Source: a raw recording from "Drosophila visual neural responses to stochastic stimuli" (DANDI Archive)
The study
The authors image motion-detection neurons in the optic lobe of living Drosophila that view visual stimuli, and alter ion channel expression in single cell types to ask how the timing of excitatory and inhibitory inputs sets the speed tuning of motion detection. T4 (light edges) and T5 (dark edges) are direction-selective cells.

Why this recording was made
It is one of many from flies of different genotypes. Going by its label (T4T5_GC6f_TNT), this female is a genetic control carrying a tetanus toxin transgene with no target cell type, for comparison with flies in which the toxin blocks synapses of a chosen cell type. T4 and T5 carry GCaMP6f (brighter when calcium rises), imaged by two-photon microscopy. Left panel: fluorescence at fixed contrast. Right panel: change from each pixel's 25th percentile in the clip (dF/F, black -48.6%, white +534.4%). The clip covers 0 to 59.69 s, the first 780 of 12762 raw frames, 4 averaged per frame (about 0.31 s apart, assuming 13 Hz; the series header says 3 Hz), smoothed by 1 px. Frames appear already motion-corrected, which can leave black margins and jumps. Horizontal stripes or uniform flicker are probably stray stimulus light. Stimulus identity and times are not stored; scale and orientation are unknown. The clip was not chosen for its content and may be uneventful.

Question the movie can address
Does T4/T5 calcium signal change during this minute, and if so where, when and for how long?

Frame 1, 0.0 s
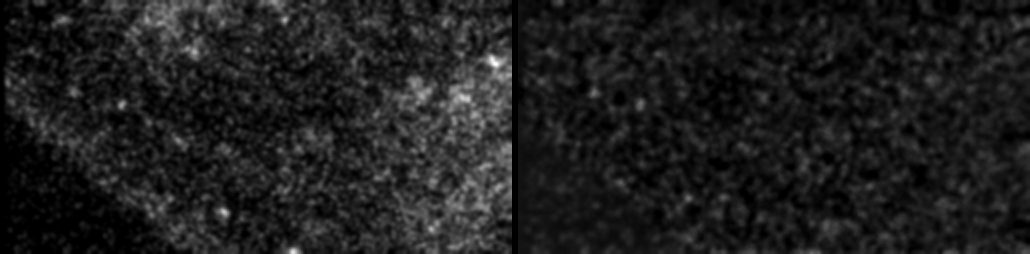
T4 and T5 neurons compute the direction of visual motion for each small patch of the fly's view. From other work, T4 dendrites in the medulla and T5 dendrites in the lobula combine excitatory and inhibitory inputs arriving with different delays from neighbouring points in space. When an edge moves the preferred way, the cell depolarises, calcium enters through voltage-gated channels, and its axon releases transmitter in one of four direction-specific lobula plate layers. The study asks how input timing sets the speed these cells prefer. This control fly carries the toxin transgene without a target cell type, so its synapses should work normally.

GCaMP6f reports calcium in the T4/T5 processes, which form a dim, fine-grained neuropil that ends at an oblique border against an unlabelled corner. The brighter flank and a few bright puncta could reflect denser arbors, more indicator or higher resting calcium; baseline brightness cannot separate these. This is probably lobula plate, but the frame does not prove it.

The cells appear to be near their resting calcium level: dF/F is low and speckled throughout, and the close-up shows only scattered, weak spots at the scale of photon noise. No group of processes stands out as responding, though weak activity could be hidden.

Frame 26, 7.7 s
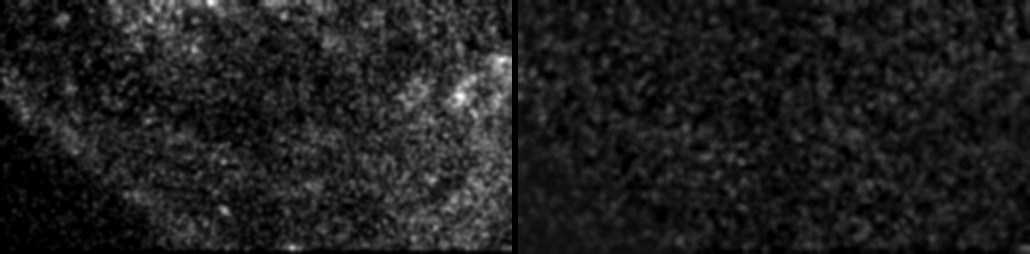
T4/T5 processes make one brief, local response in the first two seconds and then rest. By 0.3 s a small patch of neuropil beside the brighter flank has risen, and by 0.9 s a second patch nearer the flank joins it, each climbing to roughly 200% dF/F with fluorescence rising too. A weaker lift spreads through the surrounding tissue and along part of the oblique border. The patches fall from 1.2 s, and by 1.8 to 2.2 s dF/F is close to uniform speckle, where it stays through 7.7 s.

Patches larger than the surrounding grain fit a few neighbouring terminals depolarising, admitting calcium, then clearing it within about a second, which GCaMP6f is fast enough to follow. Because T4/T5 are retinotopic, a local feature in the fly's view could drive such a subset, but with no stimulus record this is a guess. The unlabelled corner does not brighten with the patches, and the flank keeps its alignment, so stray light or tissue shift is unlikely to explain them.

The bright puncta on the flank persist with little dF/F, so they probably reflect dense or indicator-rich arbors rather than ongoing responses.

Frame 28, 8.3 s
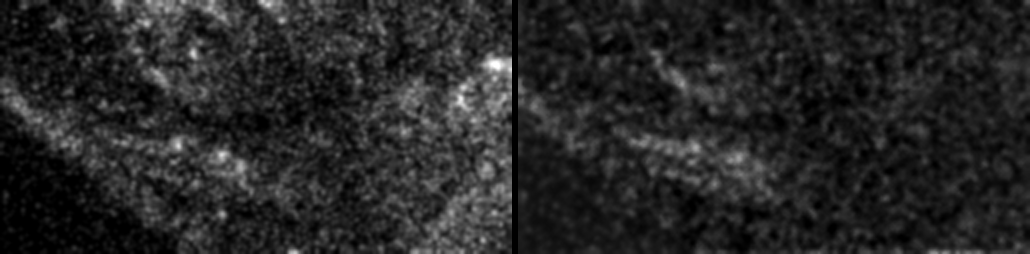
A large group of T4/T5 processes has begun a clear calcium response, far more extensive than the brief patches near 0.9 s and in a different part of the neuropil. At 7.7 s they were at rest. By 8.0 s a faint rise had appeared inward of the oblique border, and by 8.3 s it had sharpened into an elongated band, with a shorter strip deeper in the neuropil and a weaker rise along the border itself. Fluorescence and dF/F rose together, while the bright flank and its puncta barely changed.

Many neighbouring processes are probably depolarising together and admitting calcium through voltage-gated channels, as when an edge or pattern moves across their part of the view. Separate strips with quiet neuropil between them would fit terminals in different lobula plate layers, but layer identity and stimulus remain guesses. Stable puncta argue against tissue shift as the main cause, and the oblique, local shape argues against stray light. The signal was still climbing at 8.3 s, so its peak and duration are unknown.

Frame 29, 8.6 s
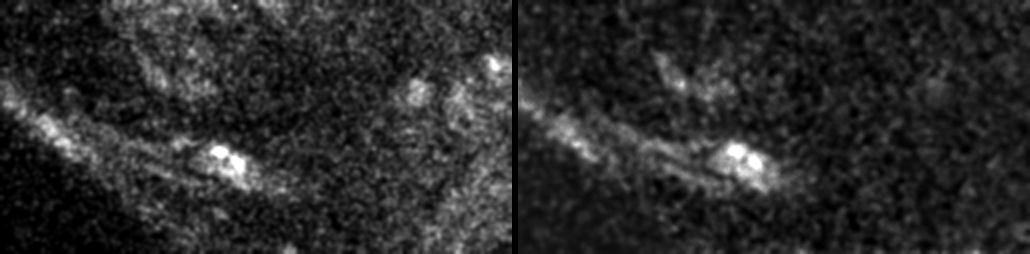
The T4/T5 response has become stronger and much less even, with calcium climbing most steeply at one end of the band inward of the border. Two adjacent spots there were only modestly raised at 8.3 s. They now approach the top of the dF/F scale, within a broader active patch, while a third spot farther back along the band has weakened. The border strip also brightened, and the deeper strip spread to neighbouring processes.

The hot patch probably holds a few terminals or branches that are strongly depolarised, with calcium entering faster than pumps can remove it. Since T4/T5 are retinotopic, drive may be shifting to cells viewing a neighbouring point, but cells with stronger tuning or denser indicator could look the same. The rest of the band resolves into thin, parallel active strands, which fits aligned neurites or layers.

Near the bright flank, one small spot brightened with only a faint dF/F rise, so a response there is uncertain.

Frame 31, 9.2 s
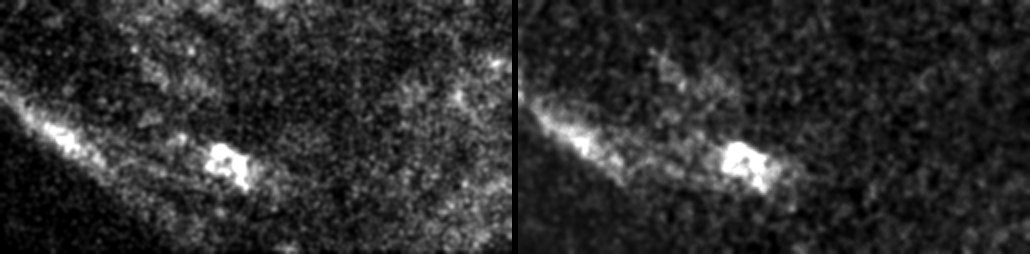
The T4/T5 response is being redistributed: calcium keeps climbing in processes along the oblique border while it falls in the strands leading to the hot patch. The border strip strengthens and lengthens steadily from 8.6 to 9.2 s, in both fluorescence and dF/F, and its core now nears the top of the dF/F scale. The hot patch widened by 8.9 s and then held its place; it saturates the display, so any further rise is hidden. The deeper strip had weakened by 9.2 s.

Falling strands suggest those processes lost excitatory drive and are clearing calcium, while border terminals still receive it. A feature moving across the retinotopic map could do this, as could layers tuned to different directions; these frames cannot separate them. Tissue shift is unlikely to explain the border rise, because the hot patch stayed put.

The spot near the flank had faded by 8.9 s, so it was probably noise or slight movement.

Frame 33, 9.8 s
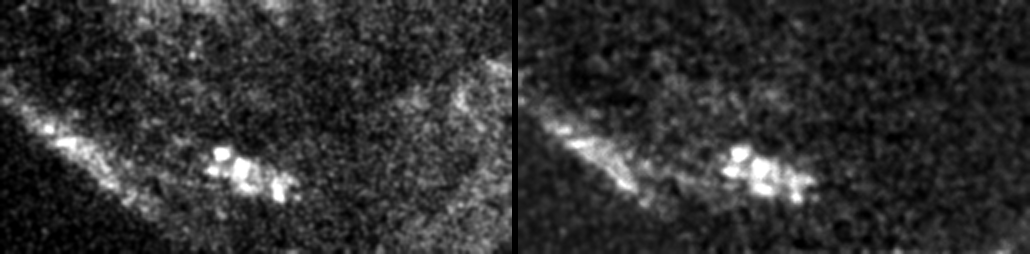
T4/T5 activity is now travelling along the tissue: new processes are recruited ahead while those active earlier begin to clear calcium. Beyond the hot patch's far end, a small branched group that was barely raised at 9.2 s appears at 9.5 s and strengthens by 9.8 s. Meanwhile the older patch breaks into separate bright spots as the calcium signal between them falls. The border strip changes in the same direction: its earlier core dims after 9.5 s while its leading end extends along the border. The deeper strip has nearly returned to baseline.

This parallel advance favours a feature moving across the retinotopic map, exciting neighbouring columns in turn, over layers simply switching on at different times, though the stimulus remains unknown. The remaining spots are probably single terminals or small clusters with slower clearance or later drive. Several stay in place, so sideways tissue drift cannot explain the advance; a slight focus change could still alter some detail.

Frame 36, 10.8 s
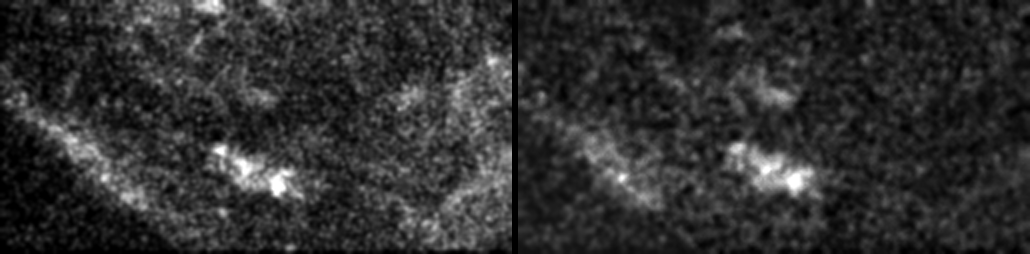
The T4/T5 response has passed its peak in most processes, while calcium stays high at the leading end. In the hot patch, the trailing spots hold through 10.2 s, then fade by 10.8 s, leaving the far-end group brightest. The border strip weakens after 10.2 s, its earlier core most, and its remaining activity lies farther along in the same direction.

This supports excitation passing across neighbouring retinotopic columns, with calcium pumped out behind it. GCaMP6f usually decays within about a second, so trailing spots that stayed bright for nearly two seconds probably kept receiving input, as from a slow or wide feature; strong calcium loading could also prolong them.

Deeper in the neuropil, a small group visible faintly from 10.2 s becomes a compact, modest rise by 10.8 s, so the deeper activity had not simply ended. It may be another layer responding late or weakly. A lone bright dot at 10.2 s lasted one frame and is probably noise.

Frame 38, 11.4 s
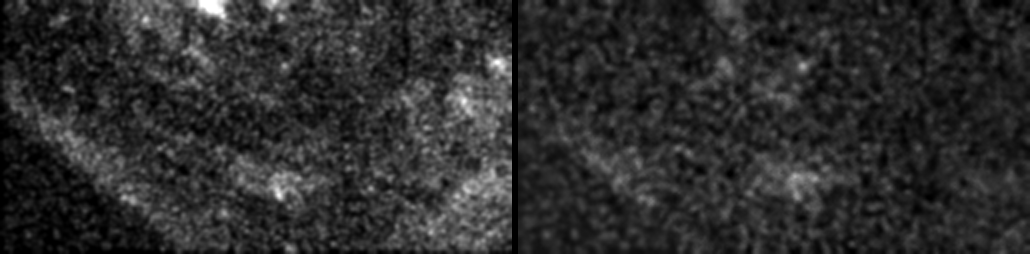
T4/T5 processes are now clearing calcium in all three responding zones, about three seconds after the response began. The hot patch falls first: its trailing spot is gone by 11.1 s, and by 11.4 s only a weak glow remains at the leading end. Along the border, the earlier core has already dropped by 10.8 s, while the leading part and the compact deeper group largely hold through 11.1 s and then sink by 11.4 s.

Excitatory drive to these processes has probably stopped, letting pumps and exchangers outpace entry; a fall within a few tenths of a second fits GCaMP6f decay. The trailing-to-leading order of the fall matches the order of the rise, as expected if a feature has passed across the retinotopic map.

As these zones fade, a bright structure at the field's edge, opposite the border, starts to rise. It climbs from 10.5 s and by 11.4 s is up by about 100% in both fluorescence and dF/F. The flank keeps its position, so a shift in the imaged plane is less likely than calcium rising in processes that lie partly outside the field, reached late by the same drive. Being cut off by the edge, it cannot be identified.

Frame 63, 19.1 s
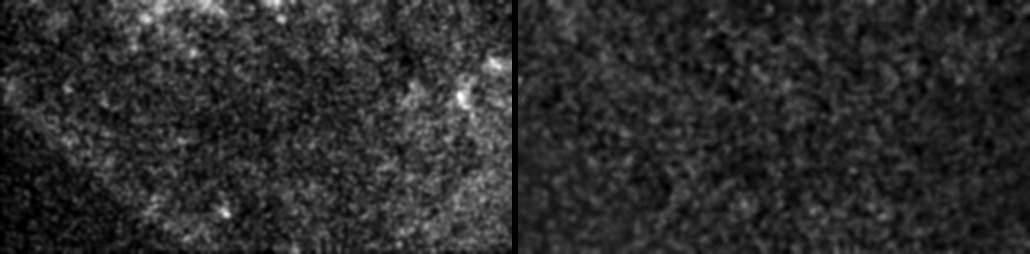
T4/T5 processes return to rest only after a weak second rise. The hot patch is near its low point at 12.0 s, then recovers, first at its far end at 12.3 s and then farther back along the band from 12.6 to 14.2 s, with faint matching lifts on the border strip near 13 s and in the deeper strip near 14 s. By 15.4 s these have gone. The response therefore lasted about six and a half seconds, strong for just over three.

A signal that falls and rises again is not simple slow clearance, so the processes probably received a second, weaker drive. Its order along the band, from far end back, is the reverse of the earlier sweep, as if motion had returned the other way; the rise is small, so this is tentative.

The bright structure at the field's edge stays high through 14 s and fades by about 16 s. A brief weak flicker in the compact deeper group at 16.9 s is the only later candidate.

The unlabelled corner has roughly doubled in brightness since 8 s and stays high, lifting dF/F across the tissue. That is probably stray light from a brighter stimulus display. The cells' silence under it fits neurons driven by change and motion rather than by steady brightness.

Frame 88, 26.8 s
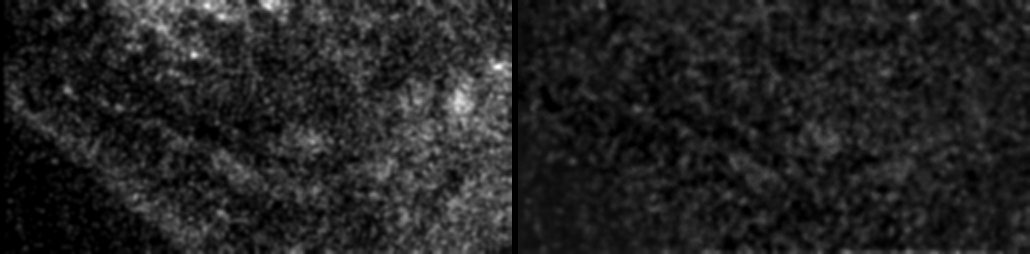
T4/T5 processes make a series of weak, brief calcium rises that move from place to place. From 21.2 to 22.8 s dF/F lifts in upper neuropil well inside the border. At 23.1 to 23.7 s a patch farther along in the same neuropil takes over, up by roughly 100%, with a fainter rise in the inward band; both have faded by 24.3 s. At 25.8 to 26.5 s the tissue next to the bright flank brightens where it did at 0.9 s, and a small patch between it and the band starts to rise at 26.8 s.

The shift along the upper neuropil fits a feature crossing neighbouring retinotopic columns. Return to the same site beside the flank about 25 s after the first response points to a repeating visual drive rather than chance or a focus shift, and the flank itself keeps its alignment.

The unlabelled corner darkens steadily from about 22 to 26 s, probably because the stimulus display is dimming. These weak rises therefore coincide with falling light, while the strong episode began as light rose. T4 responds to brightness increments and T5 to decrements (PMC5582866), so dark edges weakly driving T5 is a reasonable guess, though both cell types carry the indicator here.

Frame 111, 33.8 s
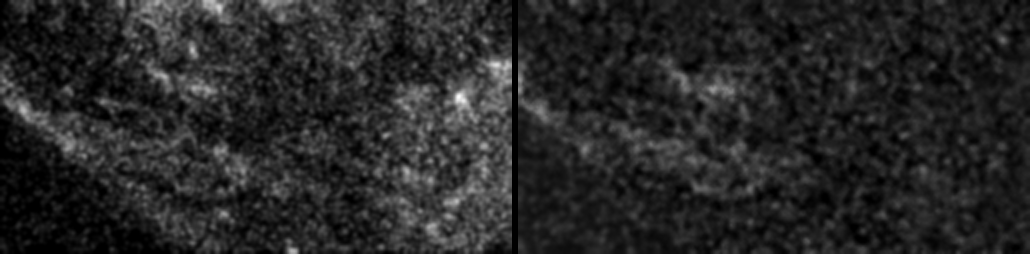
T4/T5 processes have entered a second extended calcium response after about 18 s with only weak activity. A small patch next to the earlier band site rose at 27.1 s, and others, lower in the neuropil and beside the flank, brightened briefly between about 29.2 and 31.7 s; the tissue was quiet at 32.3 to 32.6 s. At 32.9 s a faint strand inward of the border and the deeper strip begin to rise. By 33.8 s, calcium has risen along the near end of the border, in a broad band of strands inward of it and in a shorter, broken strip deeper in. Fluorescence and dF/F agree, while tissue on the opposite side stays quiet.

This border, band and deeper-strip arrangement repeats the first episode, which fits a new visual event driving the same terminal zones. The rise is moderate and spread out, with no saturated patch; it may be still building or more weakly driven. Its direction of travel cannot yet be told.

The unlabelled corner, dark since about 26 s, starts to brighten again with the response, as it did in the first episode. A rise in display light therefore probably accompanies both, which would suit light edges, but the local strips themselves are calcium, not stray light.

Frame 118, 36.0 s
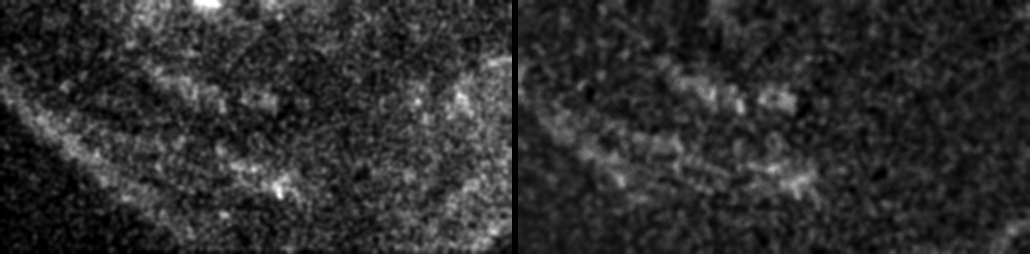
The second T4/T5 response comes in two pulses, while one group of processes stays active between them. In the first, the deeper strip and the rear of the inward band sharpen at 34.2 s; by 34.5 s the border strip has strengthened and the band's activity has reached its far end. Most processes then fall close to the grain by 35.4 s, fast enough for GCaMP6f once excitation stops. A patch at the band's far end remains and grows again by 35.7 s. By 36.0 s the border, band and deeper strip are active once more, and the strongest new activity is at their far ends, including a new cluster beyond the earlier deeper strip.

The first pulse therefore advances in the same order as the first episode, as if drive were passing across neighbouring retinotopic columns. The second starts where the first ended. A feature that reverses, or a second one entering from the other side, could do this; the far-end patch probably kept receiving input between the two.

The bright structure at the field's edge, opposite the border, also rises at 35.7 s, again late relative to the first sweep. The flank keeps its alignment, so a focus shift is unlikely to explain the return.

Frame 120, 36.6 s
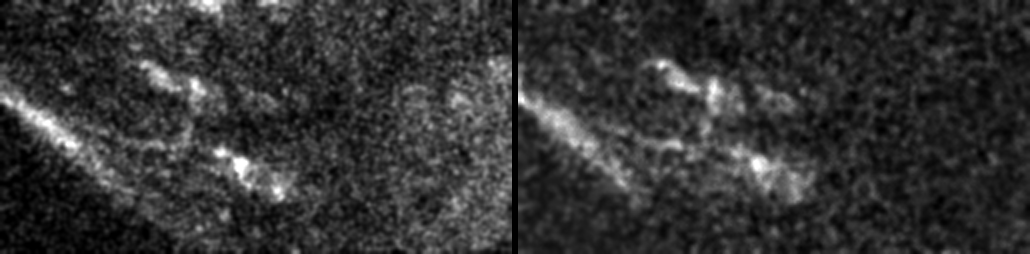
The second pulse is building into a strong T4/T5 response, and calcium is moving back from the far ends of the active groups toward their near ends. From 36.0 to 36.6 s, the border strip brightens most away from its earlier leading end. The deeper strip condenses into a few intense clumps while its far cluster weakens. In the inward band, a bright spot emerges behind the far-end one that led at 36.3 s.

All three zones shift the same way, opposite to the first pulse, so drive is probably reaching neighbouring columns in the reverse order, as when a feature returns or a new one enters from the other side. The same processes respond to both sweeps, which means these zones cannot simply be assigned to opposite preferred directions.

A thin active process now nearly bridges the deeper strip and inward band, probably a calcium-filled neurite crossing between terminal zones.

The flank keeps its position while the response grows, so a focus or tissue shift is unlikely to explain it.

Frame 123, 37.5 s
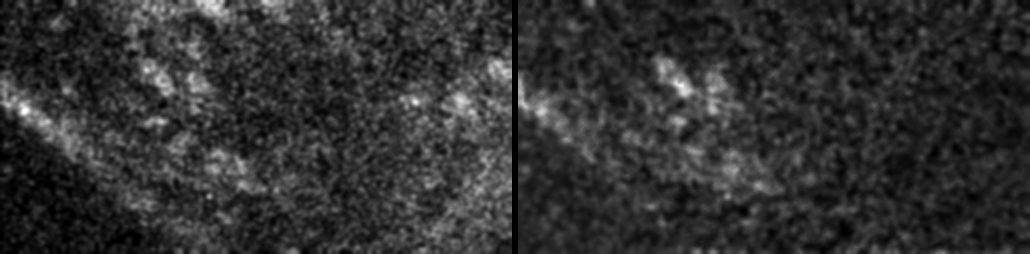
The second T4/T5 pulse peaks and begins to clear, with the leading ends falling first. By 36.9 s the inward band's far-end spot has lost about half its dF/F, while the near end of the border strip still climbs. By 37.2 s the border strip is also fading. At 37.5 s calcium remains highest in the deeper strip's near clump and at the border's near end. In all three zones the far ends peaked about half a second to almost a second before the near ends, so drive probably reached neighbouring columns in the opposite order to the first episode; unequal clearance alone would not set the order of the peaks.

At 36.9 s the thin process resolves into one continuous line that leaves the deeper strip, bends sharply and runs back toward the border. It therefore looks less like a bridge to the far-end patch than a single calcium-filled axon or branch. It breaks up by 37.2 s, leaving a bright spot near the deeper strip. Thin neurites clear calcium quickly, which would account for its short life.

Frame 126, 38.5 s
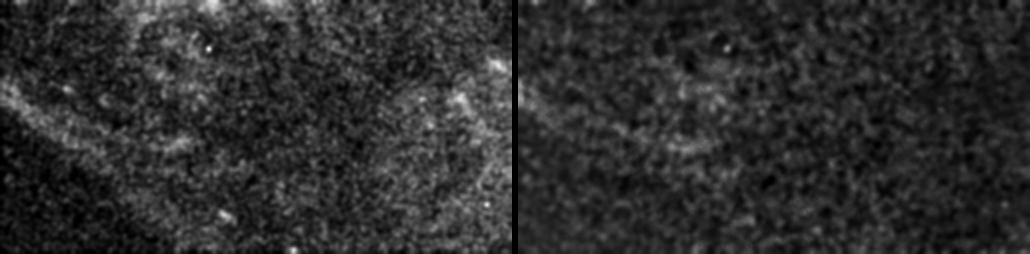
T4/T5 processes are clearing the calcium of the second pulse, and most are back near rest about a second after its peak. The inward band's far end has already emptied, and the rest of the band is weak by 37.8 s. The deeper strip's near clump also falls at 37.8 s, breaks into small pieces by 38.2 s and is only a faint glow at 38.5 s. The border's near end declines more slowly and stays slightly raised. This decline fits lost excitatory drive, with pumps and exchangers lowering calcium at the speed GCaMP6f usually reports. From its first faint strands at 32.9 s, the second episode has lasted between five and six seconds, similar to the first.

The spot near the deeper strip sharpens at 37.8 s, then fades, perhaps a single terminal or varicosity clearing late. A weak short strand in the inward band at 38.5 s could be leftover or new drive, but is barely above the grain.

The unlabelled corner stays bright as the response ends. Stray light, and probably the display, therefore remains high while the cells fall silent.

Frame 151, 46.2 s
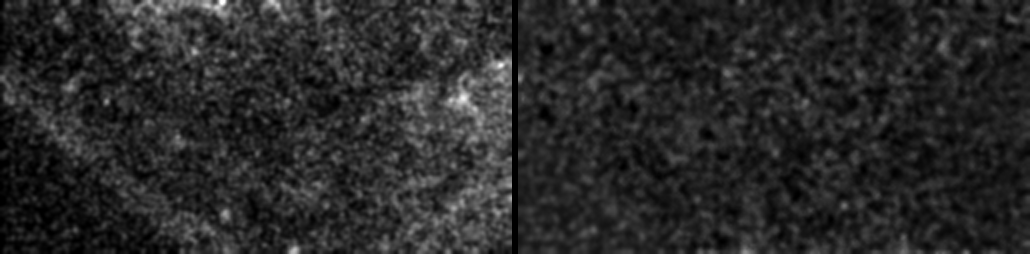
T4/T5 processes finish clearing calcium and then stay at rest, with no new response through 46.2 s. The border's raised near end and the weak strand in the inward band are lost in the dF/F grain by 39.7 s, so the strand was probably leftover calcium or a very brief input. After that, only small specks come and go in different places, as expected from noise.

The cells are quiet although the unlabelled corner stays as bright as it became during the response, which lifts dF/F evenly by about 35% across the tissue. That lift is probably stray display light, not calcium. Silence under a steady bright display, as after the first episode, fits neurons that answer motion and change, with little spontaneous activity.

No later weak rise appears here, unlike at 12 to 14 s. Because the same tissue can clear within about a second, the earlier rise probably reflected renewed input rather than generally slow clearance. In the second episode the return pulse was already part of the main response.

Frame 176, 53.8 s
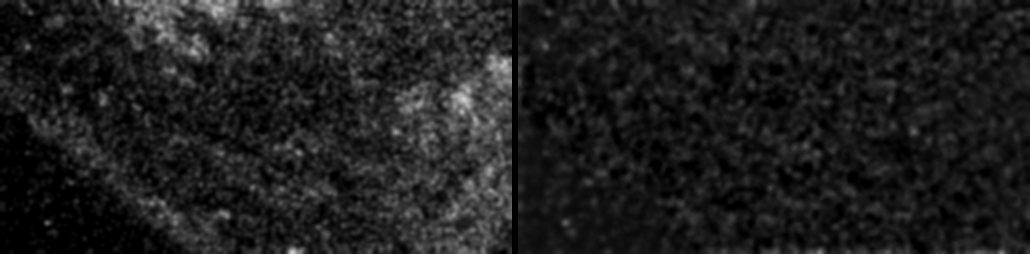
T4/T5 processes stay near rest at first, then give another chain of weak, brief calcium rises. At 48.3 to 48.9 s a patch in the upper neuropil brightens in fluorescence and dF/F, with fainter lifts in the inward band; a neighbouring patch follows at about 49.2 s. At 50.5 to 50.8 s two brighter patches appear, one beside the flank and one slightly inward, each well above 100% dF/F, and fade by 51.7 s. A small patch lower in the neuropil rises from 52.9 to 53.5 s.

These sites are not random. The upper patches are those of 22 to 24 s, here taken in the opposite order, and the pair at 50.5 s lies where the two patches of 0.9 s did. Repetition at the same places, about 25 and 50 s later, makes a repeating visual drive of the same terminals much likelier than focus shifts. The reversed order hints that the motion ran the other way, though the rises are weak.

The unlabelled corner darkens from about 46 to 50 s, as it did at 22 to 26 s, probably because the display dims. Weak responses again accompany falling light, which would suit T5 and dark edges, as a guess. That dimming also explains why dF/F is lower almost everywhere by 53.8 s.

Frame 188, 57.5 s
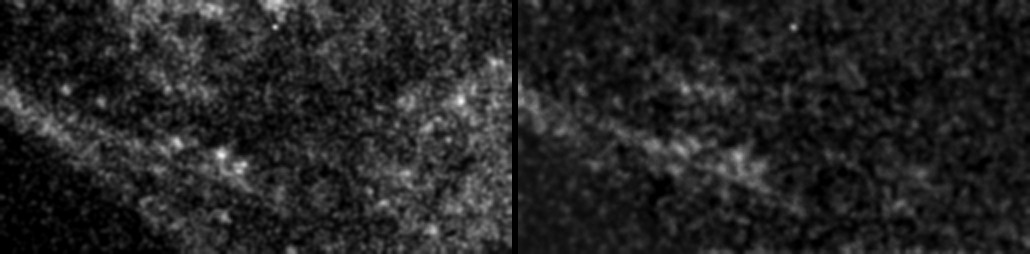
T4/T5 processes have begun a third calcium response after staying at rest through 56.3 s. A faint strand appears at one end of the inward band at 56.9 s, and by 57.2 s it is clear, with faint rises at the border and deeper strip. By 57.5 s the activity has spread along the band into several brighter clumps with a thin extension beyond them, while the deeper strip rises weakly and one end of the border strip brightens. Fluorescence and dF/F agree in the band, so many neighbouring processes are probably depolarising and admitting calcium together. The spread could reflect drive moving across retinotopic columns, but a single step cannot show this.

The same three zones were active in both earlier episodes, which fits stable terminal zones. Onsets at 8.0, 32.9 and 56.9 s, about 24 to 25 s apart, match the slow cycle of stray light and strengthen the guess of a repeating stimulus sequence.

The flank keeps its alignment, so tissue shift is unlikely to produce this aligned rise.

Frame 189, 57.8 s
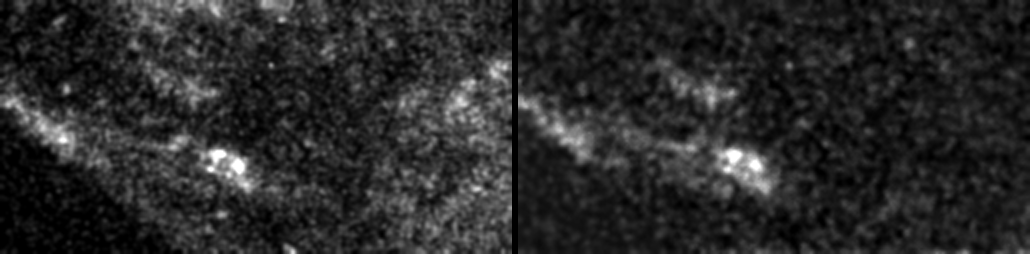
The third T4/T5 response has steepened and become uneven within one 0.3 s step, with calcium concentrating near the leading end of the inward band. Two adjacent spots there, only moderately raised at 57.5 s, now reach the top of the dF/F scale, with a smaller third beside them. Clumps farther back and the thin extension beyond have weakened. The border strip strengthens, and the deeper strip gathers into brighter clusters.

A few terminals are probably strongly depolarised, with calcium entering faster than it is removed, while drive to those behind declines. This could be excitation shifting across retinotopic columns, or stronger tuning or more indicator in those cells.

The sequence closely resembles 8.3 to 8.6 s, which suggests the same cells are reliably driven by a similar event. The second episode built differently, so stimuli may alternate rather than simply repeat every 24 to 26 s; this remains a guess.

Rounded outlines across from the border soften again, so a focus shift may alter detail but not explain this local rise.

